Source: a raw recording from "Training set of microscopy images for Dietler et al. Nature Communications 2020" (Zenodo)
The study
The authors gathered phase-contrast images of live budding yeast (Saccharomyces cerevisiae, W303 background per the paper) to train YeaZ, a neural network that segments yeast cells. The collection mixes normally growing, cell-cycle-arrested mutant and DNA-damaged cells, so that it covers varied cell appearances.

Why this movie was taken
It is one of many training recordings and was not chosen for a particular event; it may be uneventful. Its genotype, sugar (glucose, galactose or raffinose in the collection), treatment and any stimulus times are not recorded, and there is no designated control. Per the general methods, cells grew in a CellASIC microfluidic chip in synthetic complete medium and were imaged with a 60x objective. There is one greyscale phase-contrast channel and no fluorescent marker; bright rims around cells are optical halos. The single panel is 300 x 330 pixels at about 0.108 µm per pixel (inferred), or about 32 x 36 µm. It has 30 frames, inferred to be in time order; the frame interval, its regularity and the real times are unknown. The field is a crop of a larger image, with fixed contrast and no registration, so whole-field shifts may remain and cells may lie outside the view.
Question the movie can be used to answer: what, if anything, changes in the number, size, shape, position and internal appearance of the cells over the 30 frames?

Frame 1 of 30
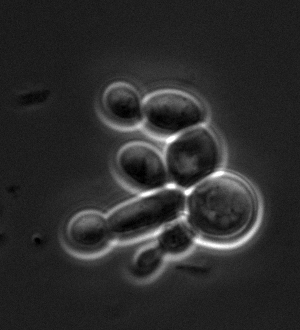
This is a small clone-like cluster of budding yeast, in which each wall-bound cell grows by sending secretory vesicles to a polarised site. A daughter normally swells from the mother as a bud, receives a nucleus and vacuole, and is cut off by a septum, often staying attached until wall enzymes digest the join. Turgor pushes the wall outward while actin and Cdc42 decide where new wall is added. With no recorded treatment, the movie can only ask whether these cells bud, enlarge, reshape or change inside.

The cluster holds about nine cell bodies, pressed into flattened contacts. At least three pairs look like mother and bud, or recently divided cells still touching: a small round body on the upper oval cell, another at the tip of the elongated cell, and two small bodies joined at the lower edge. Whether cytokinesis is complete cannot be told from phase contrast.

The cells are strikingly unequal. One is round, roughly 7–8 µm across, with a paler, granular interior, perhaps from a large or fragmented vacuole, an old or arrested state, or declining health. The elongated cell suggests prolonged polarised growth, as in a delayed cycle, though crowding or genotype could also explain it. One frame cannot show who is growing.

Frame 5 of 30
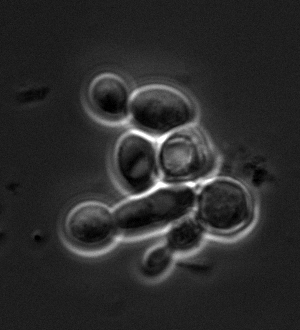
The large round cell has ruptured, losing turgor and part of its contents. Between frames 1 and 2 its diameter falls from about 7 to 5.5 µm, its interior turns dark and granular, and ragged material appears just outside its wall and stays there. Its neighbours do not shrink, which argues against an osmotic change in the medium. The wall probably failed locally, letting cytoplasm escape while the stretched elastic wall recoiled. This supports the declining-health reading in the first note; the cause is unknown.

The adjoining vacuolated cell first bulges slightly into the space left by the rupture, so it still has turgor through frame 4. By frame 5 it abruptly distorts: a pale, round compartment dominates it, with folded contours between that and the outer edge. It is probably collapsing too, its membrane or vacuole separating from the wall, and the neighbouring middle oval cell has been pulled or pushed into a new position.

The elongated cell's round partner is growing, widening from about 4.2 to 4.9 µm, but no new bud has emerged on any cell.

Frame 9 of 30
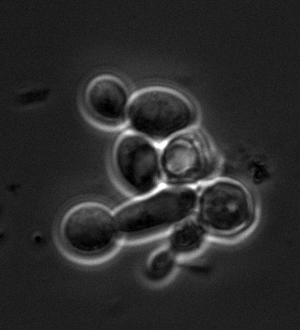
The living cells are enlarging without budding, as in G1 or a held cycle. The elongated cell's round partner grows most, from roughly 4.9 to 5.7 µm, while the elongated cell barely changes length. If the two are still connected, the mother is probably sending secretory vesicles and wall material into a bud that now expands evenly all round. That is a large bud, consistent with delayed division, but a separated daughter growing on its own would look the same. The upper oval cell and its round partner also swell slightly, each staying smooth and unbudded.

The middle oval cell is alive as well: its pale vacuole changes from a narrow oblong to a rounder, then broader form, as vacuoles do through fusion, fission or reorientation, and the cell itself widens slightly.

The ruptured cell does not reinflate, gaining only a persistent bright granule, and its collapsed neighbour keeps its folded contours and pale round compartment. This lack of recovery makes death likely in both. The two small lower bodies show no clear growth, and no new bud appears.

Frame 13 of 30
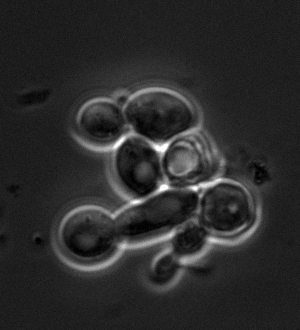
The upper pair has probably finished separating, and budding now begins beside its contact. The round cell keeps its place through frame 11, then starts to pivot around its oval partner, moving about 1.3 µm by frame 12 and closer to the middle cell, still not touching it, by frame 13. Such a swing fits enzymes digesting the septum and freeing a stiff join, though pushing by growing neighbours could also do it. At frame 13 a small dark body appears in the cleft between the two, and a fainter one on the opposite side of their contact, next to the middle cell. These are candidate new buds; haploid yeast typically bud next to the last division site (PMC3050797). Which cell bears each is unclear, and only continued growth would rule out debris.

The timing is probably shared. In a companion crop whose stage drift matches this one frame for frame, the cells also enlarge without budding, then many sprout small buds in frames 11–13. A common release from a cell-cycle hold or a change of medium could do this; neither is recorded.

The middle cell's vacuole keeps remodelling, from a broad wedge to a compact sphere, briefly with a dark inclusion. The elongated cell's partner enlarges only slightly, and a pale round compartment, probably a vacuole, becomes distinct inside it. The two collapsed cells stay unchanged, further supporting death.

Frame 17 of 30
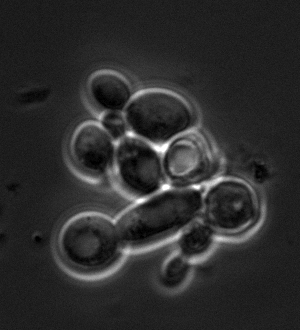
The two candidate buds are real: cells next to the old contact have entered a new cycle. The one in the outer cleft grows from about 1 µm to more than 4 µm long by frame 17, too steadily for debris. It stays against the large oval cell while the round cell moves away, so the oval cell is probably its mother, and its place beside the old contact fits axial budding. The second reaches only about 2.5 µm, wedged between the oval, round and middle cells. Its long axis points at the middle cell, as a bud's axis usually points through its neck at its mother, but it touches all three and ownership remains uncertain.

The round cell keeps rolling away from the oval cell and lies against the middle cell from frame 15, probably pried loose by these expanding buds.

The elongated cell's partner is now about 6.3 µm wide, with an enlarging vacuole, yet neither bears a visible bud while their neighbours do. This strengthens the case for a delayed cycle with continued growth. The elongated cell thickens slightly as the lower bodies shift outward. The two collapsed cells show no recovery.

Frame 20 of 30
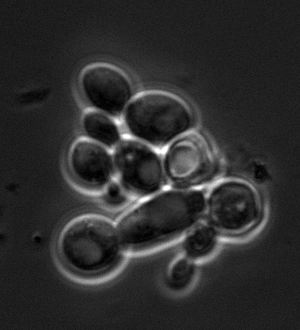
Both buds beside the old contact are still expanding, so their mothers remain well supplied and are sending vesicles and new wall into them. The first reaches about 5.5 µm long and stays against the large oval cell. The second lengthens from about 2.5 to 4 µm as it emerges from its wedge. A gap now separates it from the oval cell, which rules that cell out as its likely mother. It still touches both the round and middle cells, but its tapered end and long axis point at the middle cell, which makes that the likelier mother. Small pale bodies in the middle cell, gathered near that pole, could be vacuole fragments.

A new dark body appears in the opposite cleft, between the round and middle cells, faint at frame 18 and distinct by frame 20. It first interrupts the round cell's outline while the middle cell's edge stays continuous, so it is probably the round cell's bud. Sustained growth is needed to confirm it. The round cell is the smaller of the upper pair; if it is the daughter, budding last fits the longer G1 known in yeast daughters (PMC2756959).

The elongated cell thickens around a broader pale region, probably an enlarging vacuole pushing cytoplasm toward its ends. It and its partner remain without a visible new bud, consistent with a delayed cycle. The collapsed cells do not recover.

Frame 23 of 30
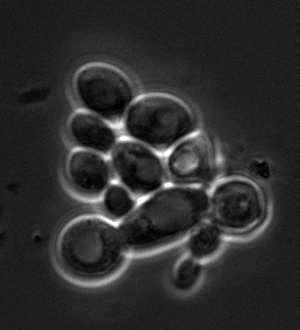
The dark body in the opposite cleft is a true bud: it expands steadily from about 1.5 to 3.5 µm and rounds up into a smooth, dense cell. Its mother is directing new wall into it. Both the round and middle cells touch it, but the second bud still points its long axis at the middle cell. Since yeast normally make one bud per cycle, the round cell is the more likely mother of this one, though no neck is resolved.

The second bud also lengthens by about 1 µm, and the round cell is pushed about 1 µm further along while barely enlarging itself, as expected when growth is channelled into buds. The first bud gains less.

The folded, vacuolated cell abruptly collapses further between frames 22 and 23, its pale compartment shrinking from about 3.5 to 2.5 µm. A dead, leaky cell giving way under pressure from growing neighbours is likely.

The elongated cell keeps thickening around its broad vacuole, without a visible new bud.

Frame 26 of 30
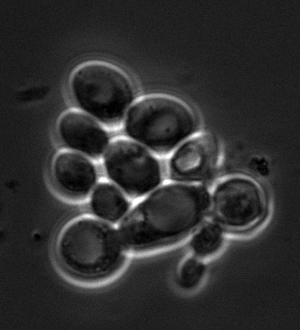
All three buds are still growing, so growth stays directed into daughters. The youngest grows most in proportion, from about 3.4 to 4.1 µm, and by frame 24 a pale round compartment is visible inside it. This is probably a vacuole, which class V myosin normally carries along actin into the bud (PMC11586526). The second bud lengthens by about half a micrometre but stays uniformly dense, while the first gains a little and its vacuole becomes clearer, with a dark spot at the edge by frame 26.

The round cell hardly enlarges but is carried outward about 1.5 µm, and a gap widens between it and the middle cell, probably as the youngest bud wedges them apart. The middle cell also widens slightly. That does not argue against its bearing the second bud, since the large oval cell, the probable mother of the first, enlarges a little too.

The large oval cell's vacuole consolidates into one oval, with a dark inclusion by frame 26. The elongated cell's narrow end becomes more granular beside its vacuole, still without a visible new bud. The two collapsed cells show no recovery.

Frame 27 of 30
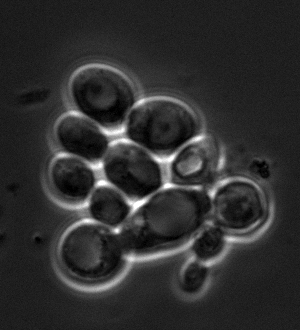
The dividing cells mainly rearrange their vacuoles over this single step, and growth is too small to judge apart from a slight widening of the youngest bud. The middle cell's diffuse pale area becomes an oblong compartment with a sharp edge against dense cytoplasm, continuing the remodelling seen earlier, though a small focus change could sharpen it too. In the large oval cell, the dark inclusion moves from the vacuole's edge to near its centre and looks broader. A particle drifting freely in vacuolar fluid, perhaps a polyphosphate granule or autophagic body, would behave this way. The first bud's vacuole keeps a similar dark spot near its edge.

In the elongated cell's partner, the vacuole lies against the far wall, leaving granular cytoplasm concentrated on the side facing the elongated cell. This could reflect organelles gathered near a shared neck, but a persisting connection is not shown. Neither cell bears a visible new bud, and the two collapsed cells remain unchanged.

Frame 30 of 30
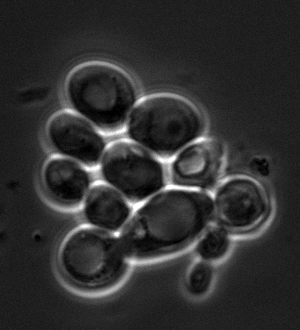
The healthy cells keep growing through the last frames, and their daughters still lead. The youngest bud widens from about 4.1 to 4.7 µm, while the first bud goes from about 6.7 to 7.2 µm and now nearly matches its probable mother. This growth carries the round cell about 0.7 µm further outward, and small pale compartments, perhaps vacuoles, become visible inside it. Whether any bud has completed cytokinesis remains unknown.

The dark inclusion in the large oval cell's vacuole shifts position from frame to frame, and the one in the first bud crosses its vacuole and is lost from view by frame 30. This supports particles drifting in vacuolar fluid, some leaving the focal plane. The middle cell's sharp oblong compartment fades again, so that shape was transient.

A smooth grey zone still spans the join between the elongated cell and its partner, without a bright dividing line. Separate cells pressed together here also lack such a line, so this does not show an open neck. The join is broad, about 2.3 µm against about 1.7 µm between the first bud and its probable mother, and has never parted, which keeps delayed division possible. The two small lower bodies only shift, and the collapsed cells never recover.

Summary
Budding yeast grow by delivering vesicles and new wall to a polarised site while turgor expands the wall. A clonal-looking cluster can therefore hold cells in very different states, as here. Between frames 1 and 2 the largest round cell ruptures and shrinks from about 7 to 5.5 µm. Its vacuolated neighbour collapses by frame 5, then again between frames 22 and 23; neither recovers. The other large cells enlarge without budding through frame 12. From frame 12 the upper pair's round cell pivots away from its oval partner, and two buds emerge beside their old contact from frame 13. The first probably belongs to the large oval cell and reaches about 7.2 µm; the second trails it and more likely belongs to the middle cell. A third appears from frame 18, more likely on the round cell, and reaches about 4.7 µm. Their growth probably wedges the cluster apart. The elongated cell and its round partner enlarge throughout without visibly rebudding, consistent with delayed division. The two small lower bodies show no growth.

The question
The movie answers this clearly for visible change and only partly for its causes. Cell bodies rise from nine to twelve through three buds (frames 13–30), though completed divisions cannot be counted. The elongated cell thickens from roughly 4 to 6 µm, and its partner widens from about 4.2 to nearly 7 µm. The ruptured cell shrinks (frames 1–2), and its neighbour distorts (frames 4–5, 22–23). The round cell rolls around its partner from frame 12, touches the middle cell by frame 15, parts from it after frame 22 and is carried outward. Vacuoles enlarge or remodel throughout. Mother–bud ownership, cell-cycle stage and cause of death stay unresolved, and unknown intervals prevent growth rates.

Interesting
1. Budding starts late and probably in step. A companion crop with matching stage drift also shows unbudded growth, then buds on nearly all its cells between about frames 10 and 15, many of them becoming elongated. A shared cell-cycle hold and release, or a medium change, could explain this (shared timing likely, cause unknown). The treatment record, a Whi5 reporter and a septin marker would test it.

2. The elongated cell and its partner grow together around enlarging vacuoles, and their broad join never parts. They may share an open neck in a checkpoint or mitotic delay, but tightly pressed separate cells look similar (low to moderate confidence). Labelled histone, septin and myosin ring would show nuclear position and cytokinesis; a cytoplasmic photobleaching test would show continuity.

3. Two touching cells fail within a few frames of each other. Wall weakness, shared age or damage, or local mechanical disturbance could link them, but coincidence is possible (death likely, link uncertain). Propidium iodide, wall and bud-scar stains, and sorbitol support across many clusters would test this.

4. A dark inclusion changes position within the large oval cell's vacuole (frames 26–30), and a similar one appears in the first bud's. They may be polyphosphate granules or autophagic bodies (drifting particles likely, identity unknown). Vacuole-membrane dye, a polyphosphate stain and autophagy mutants would distinguish them.

